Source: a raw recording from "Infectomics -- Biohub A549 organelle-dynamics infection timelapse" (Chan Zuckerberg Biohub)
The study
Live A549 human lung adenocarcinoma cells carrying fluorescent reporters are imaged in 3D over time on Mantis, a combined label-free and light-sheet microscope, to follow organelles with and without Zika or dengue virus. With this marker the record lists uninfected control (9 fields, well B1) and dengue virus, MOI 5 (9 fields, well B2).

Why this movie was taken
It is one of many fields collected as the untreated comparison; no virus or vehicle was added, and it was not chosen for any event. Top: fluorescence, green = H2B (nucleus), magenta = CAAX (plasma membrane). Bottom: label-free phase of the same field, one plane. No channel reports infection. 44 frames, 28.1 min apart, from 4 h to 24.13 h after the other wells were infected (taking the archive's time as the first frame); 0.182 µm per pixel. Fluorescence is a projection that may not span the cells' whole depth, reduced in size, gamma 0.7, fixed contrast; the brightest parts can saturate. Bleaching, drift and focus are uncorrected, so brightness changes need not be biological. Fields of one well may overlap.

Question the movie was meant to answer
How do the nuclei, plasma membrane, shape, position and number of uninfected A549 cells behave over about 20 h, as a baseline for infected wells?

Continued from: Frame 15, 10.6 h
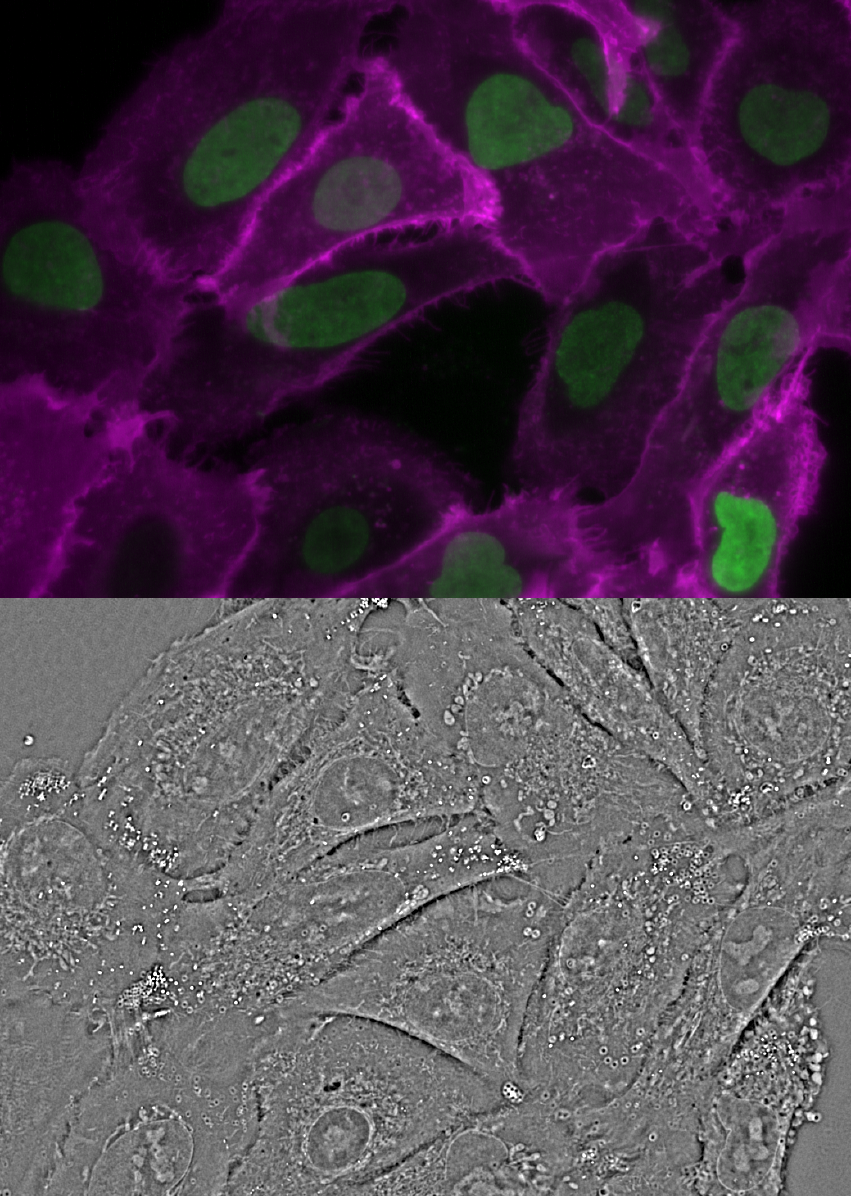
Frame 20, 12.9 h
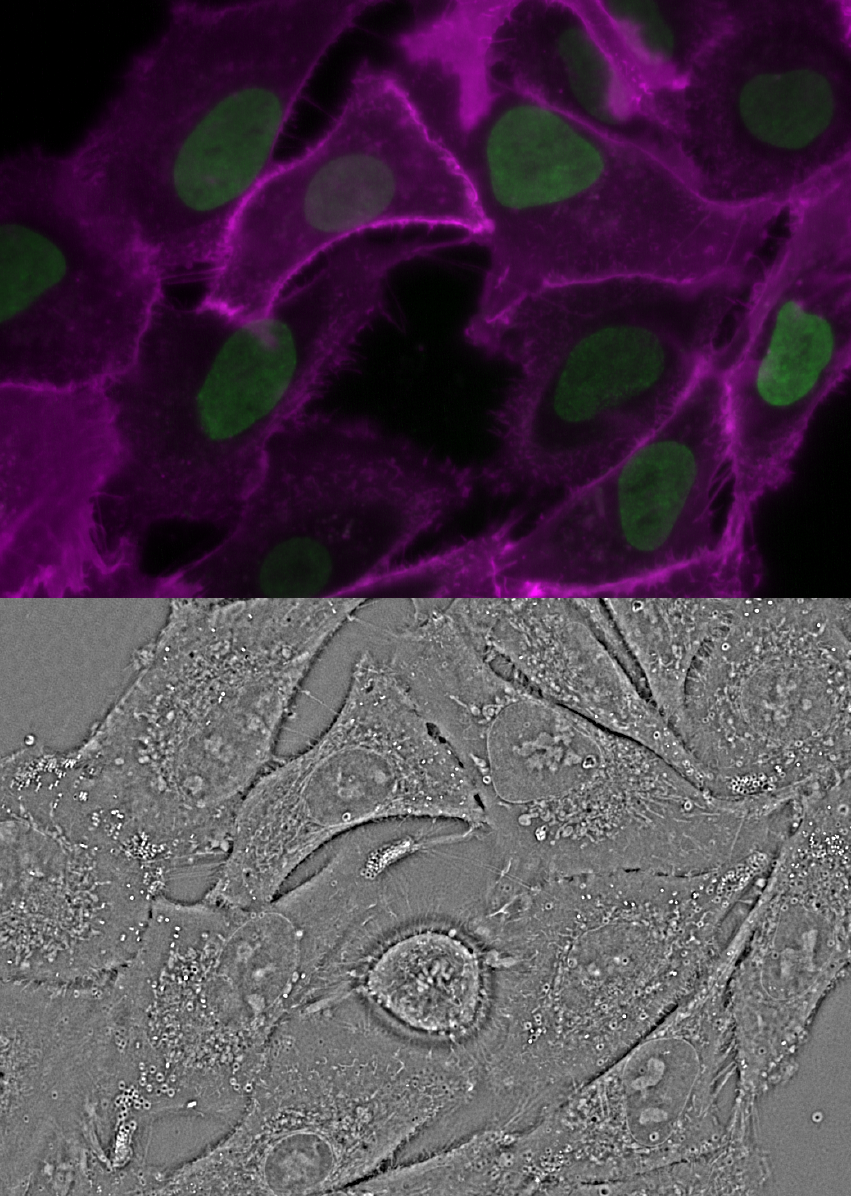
The nearly unlabelled cell in the central gap has probably entered mitosis. It was still flat and spread at 12.4 h; by 12.9 h phase shows a sharp-edged sphere with clumped contents, perhaps condensed chromosomes, and fibres tethering it to its former footprint. The fast rounding and retained fibres resemble the earlier division and argue against simple detachment. With almost no H2B signal, though, chromosome stage and early death remain unresolved, and fluorescence alone would miss the event.

On the right, two neighbours slide past each other. The strongly labelled newcomer climbs along the free edge as the adjacent nucleus moves the opposite way, passing it between 11.0 and 12.4 h. The newcomer's vesicle-like margin smooths as it elongates, so that margin was not a sign of death.

The elongated-nucleus cell draws in its rear only partly. By 12.0 h the tail is a thin, beaded strand tipped with granules; the granules then slide back, while a thread and a CAAX-lined sheet still reach the old attachment, so the rear stays tethered as the nucleus turns steeply. Fibre-spanned gaps open around the triangular cell, so contacts here loosen as well as form.

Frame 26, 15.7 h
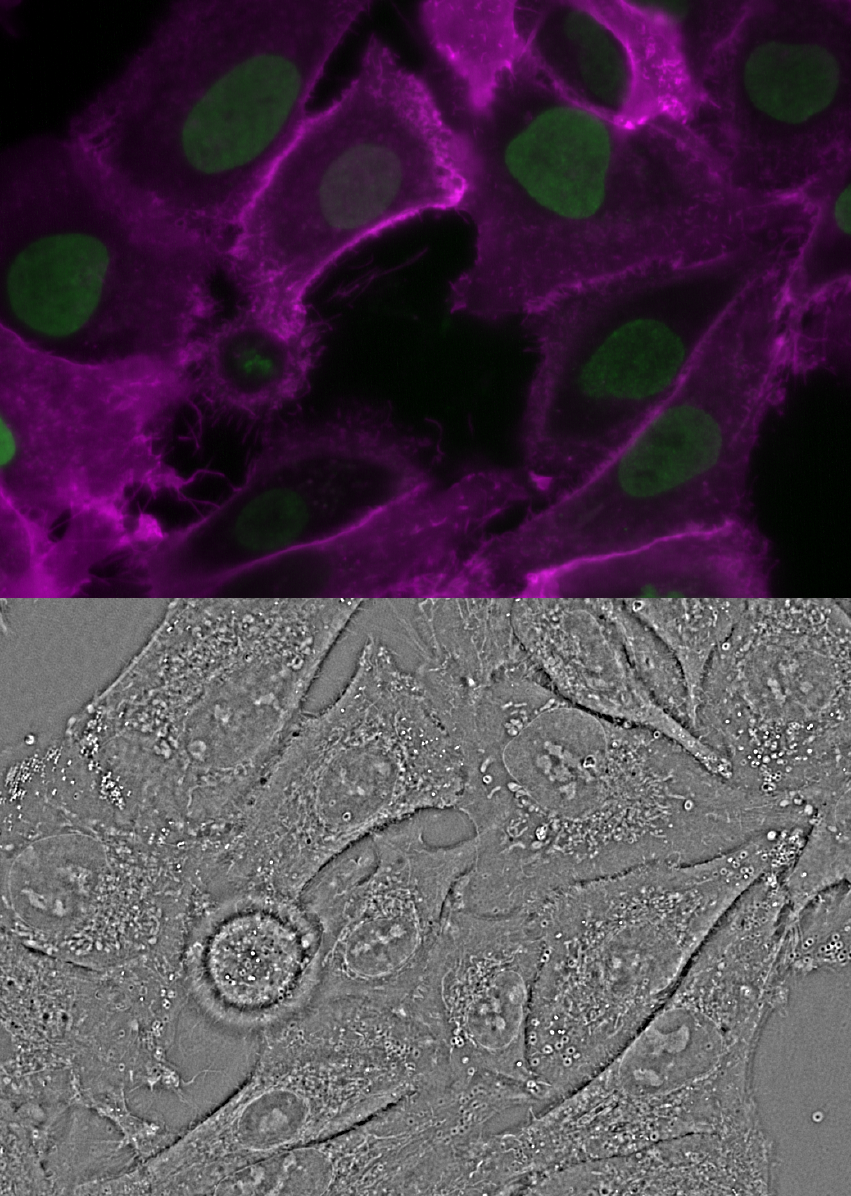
The nearly unlabelled cell completes division, settling the earlier doubt: phase shows two abutting, briefly blebbed daughters at 13.4 h, so anaphase and furrowing fit within one gap. They flatten by 14.3 h and show nuclei with nucleoli by 14.8 h, which argues for healthy mitotic exit rather than death. Both daughters inherit almost no reporter, so fluorescence still shows an empty gap.

Next to them, the elongated-nucleus cell enters mitosis. Its nucleus becomes indented at 14.3 h, before condensing. By 15.2 h it is deeply lobed with granular, condensed H2B, as in prophase; pulling by microtubules and dynein on the envelope may explain the lobing. By 15.7 h the cell is round, its chromatin clumped and faint, probably prometaphase or metaphase lifted beyond the projection. Rounding opens a fibre-crossed space beside its lower-left neighbour.

On the right, the motile newcomer keeps moving away and its nucleus nearly leaves the field, so local cell number reflects migration as well as division.

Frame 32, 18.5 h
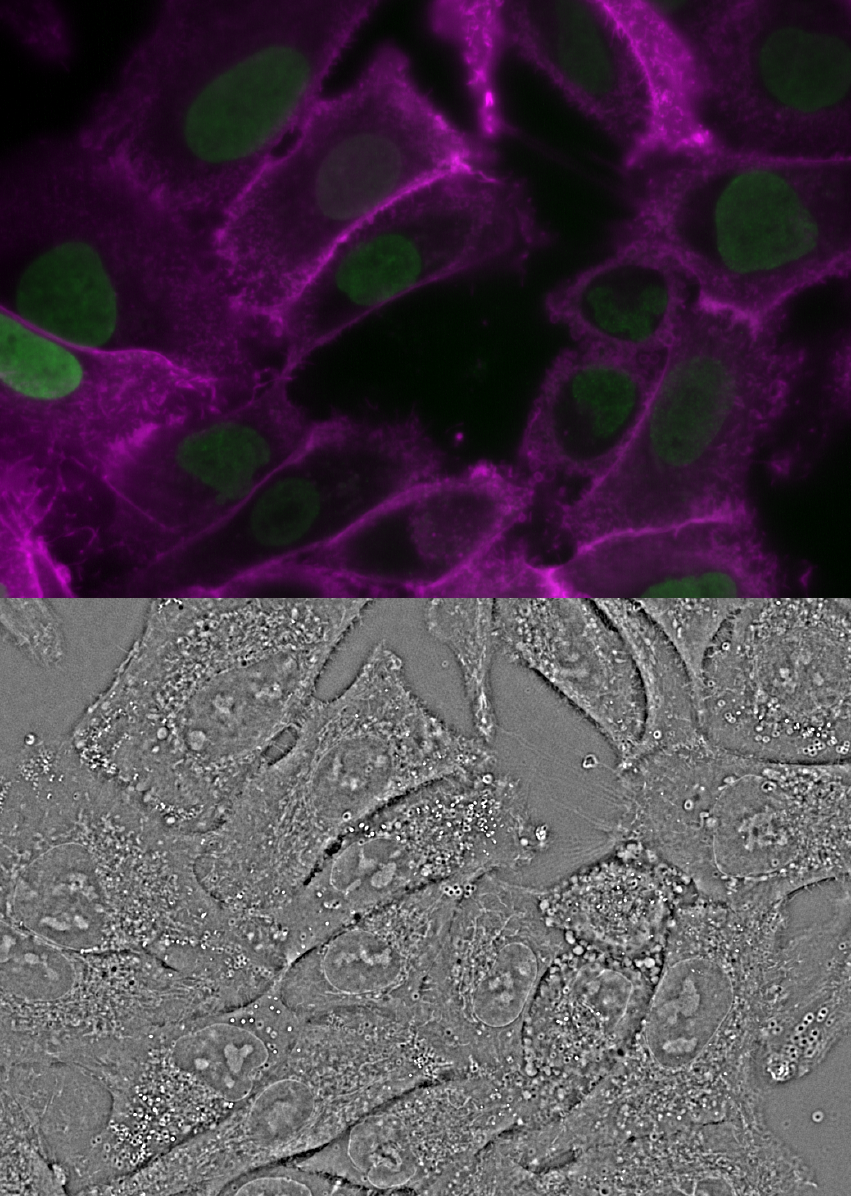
Division now comes in a cluster. The elongated-nucleus cell, round at 15.7 h, has two daughters by 16.2 h. They flatten from 16.6 h. One slides along the triangular neighbour and has a smooth nucleus by 18.5 h; the other spreads beside the shrinking fibre-crossed space, its nucleus holding nucleoli but still irregular in outline.

The cell to the right of the nearly unlabelled pair goes from interphase to a round, fibre-tethered body with ragged condensed H2B, then to two abutting daughters at 16.6 h, all within about an hour. These respread more slowly: at 18.5 h they remain compact and granular, with lobed or crescent-shaped nuclei. Late envelope remodelling or crowding could explain this; a segregation error cannot be excluded. At the lower edge, a cell with strong CAAX but almost no H2B also divides: it is round with retraction fibres at 17.1 h, two abutting bodies at 17.6 h, and flattening by 18.5 h.

Above, the large-nucleus cell retracts rightward, leaving taut CAAX fibres at 17.6 h that are mostly gone by 18.5 h, exposing bare substrate. Its nucleus notches, then smooths, consistent with transient mechanical load.

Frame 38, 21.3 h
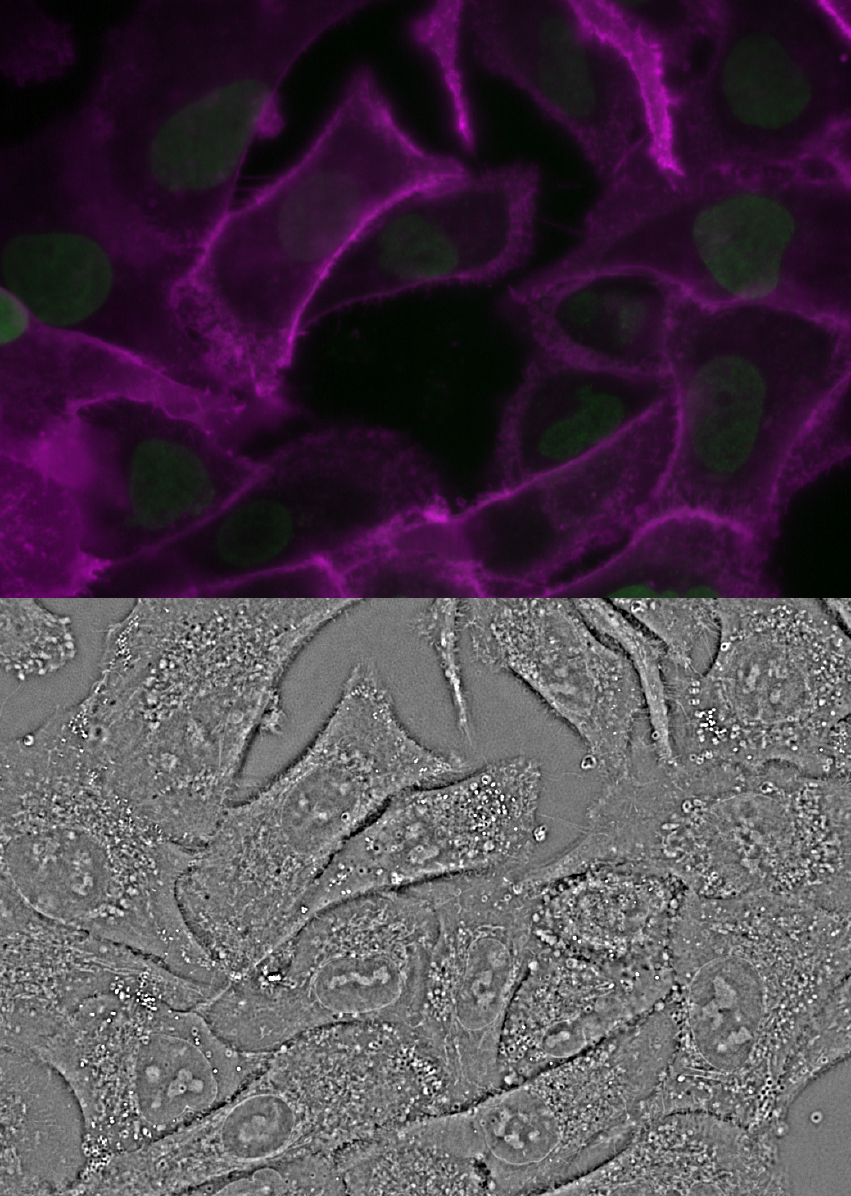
The cluster of divisions gives way to respreading, but the two slow daughters diverge. The lower one loses its rounded, granular look by about 19.9 h, and its nucleus elongates along its lower border as a weakly labelled neighbour, a daughter of the lower-edge division, slides beneath. That neighbour moves fastest before 19.9 h, then holds a long, straight CAAX border, so squeezing may help bend the nucleus. The upper daughter sheds most surface spheres and flattens into a lens, but stays granular with faint, patchy H2B, partly perhaps a focus effect. Persistent nuclear deformity keeps a segregation or envelope defect possible, although neither nucleus shows clear fragmentation.

Above the central gap, the daughter beside the triangular cell extends a broad lamella, and its nucleus follows. The cell opposite also spreads, narrowing the bare substrate from both sides. Meanwhile the slit already present between the upper-left and triangular cells widens: fibres still span its lower end at 19.0 h, then a broad opening persists, so contacts still fail as others form. Much of the common sideways shift of cells between 19.9 and 20.8 h is probably stage drift. H2B dims across most nuclei, more likely from bleaching or focus than chromatin loss.

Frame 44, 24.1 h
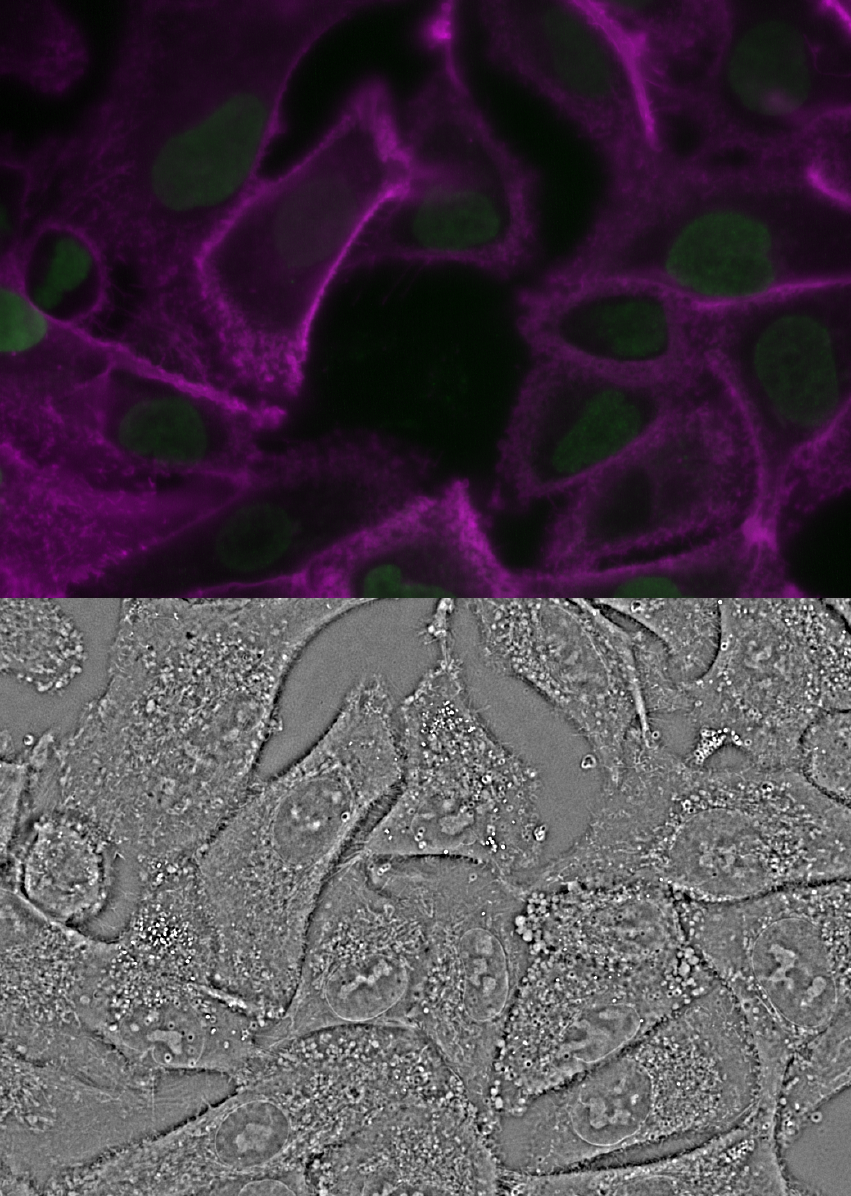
The left-hand cell divides as the slow daughters recover. It keeps a smooth interphase nucleus until 23.2 h; by 23.7 h it is a sphere tethered by fibres, with H2B in a compact, ragged bar resembling a metaphase plate seen edge-on. At 24.1 h a smaller round body holds a dense, smoother H2B mass inside a CAAX ring, and a second H2B-bearing body just shows beside it at the field edge. This is probably a daughter pair, with anaphase and furrowing inside one sampling gap.

The upper slow daughter's patchy H2B becomes more even from 22.7 h, while the lower one's lobed nucleus broadens towards an oval, favouring delayed envelope remodelling over lasting damage. Refractile spheres line their margins again, so surface calming is incomplete. Their weakly labelled neighbour retracts one end, trailing fibres at 22.3 h, then respreads beside a lasting slit.

The daughter beside the triangular cell turns its lamella upward and meets another cell's process by 24.1 h. The nearly unlabelled pair stays flat. Uninfected cells thus round, bleb and detach, mostly reversibly, so none of these alone would indicate infection.

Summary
A549 cells form a loose epithelium whose contacts are continually remade: actin-driven protrusion, contractility and adhesion move cells, while mitosis temporarily withdraws them from the sheet. From 4 h, left-margin ruffles cycled as cells spread. The lower-left cell crossed to the blebbed cell by 6.8 h, and the bare pocket closed by 9.1 h. From 9.6 h the blebbed cell calmed and flattened, while the elongated-nucleus cell began migrating.

Five divisions produced visible daughter pairs: the upper cell (5.9 h), the nearly unlabelled cell (13.4 h), the elongated-nucleus cell (16.2 h), its right-hand counterpart (16.6 h) and an H2B-poor lower-edge cell (17.6 h). Mitotic cells rounded, kept fibres to their footprint, split and respread, most within one to three hours. The 16.6 h pair stayed granular with misshapen nuclei for hours. A left-hand cell was in mitosis at 23.7 h and had probably split by 24.1 h. Other contacts failed: a slit beside the triangular cell was open by 12.9 h, and bare openings widened from 17.6 h. No death was seen.

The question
The movie answers it partly. Interphase nuclei stay mostly smooth and oval; indentations come and go (9.1 to 10.6 h), and condensation accompanies mitosis (5.4, 15.2 to 15.7, 23.7 h). Membranes ruffle, bleb, and make and lose contacts (4.0 to 9.1, 17.6 to 19.0 h). Cells exchange neighbours and shift by about a nuclear length or more within hours. Smaller shared shifts are unreliable: other fields shift together with this one, by about 4 µm from 19.9 to 20.8 h, so that part is probably stage drift. Division adds cells (5.9, 13.4, 16.2, 16.6, 17.6, probably 24.1 h), but cells also cross the field edges, so net growth cannot be stated. Fading H2B and CAAX, likely bleaching or focus, prevents an intensity baseline. This is one field, and no infected comparison is made here.

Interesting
1. A nearly reporter-negative cell passes that state to both daughters, whose H2B and CAAX stay near bare-substrate level (12.9 to 24.1 h). The lower-edge cell and its daughters lack H2B but keep CAAX, so the two reporters can be lost separately. This suggests heritable silencing or transgene loss. The inheritance is clear, the cause unknown. Sort such cells, measure transgene copies by PCR, and test reactivation with HDAC or DNA-methylation inhibitors. Phase-based segmentation would correct undercounting.

2. One cell carries surface spheres for about five hours, then flattens without dying (4.0 to 10.1 h). It could be a recently divided or poorly attached cell with weak membrane-cortex attachment; in stem cells, plating on laminin stops dynamic blebbing (PMC6414319). Recovery is certain, the mechanism a guess. Image ezrin and myosin every few seconds, with annexin V and ROCK inhibition.

3. One daughter pair keeps lobed, patchy nuclei for six to seven hours after dividing at 16.6 h, while one daughter of the elongated cell was smooth by 18.5 h and its sister only mildly irregular. Delayed envelope repair, squeezing or mis-segregation could explain this; confidence is moderate for the delay, low for cause. Image lamin and centromeres through mitosis, and compare crowded with sparse cells.

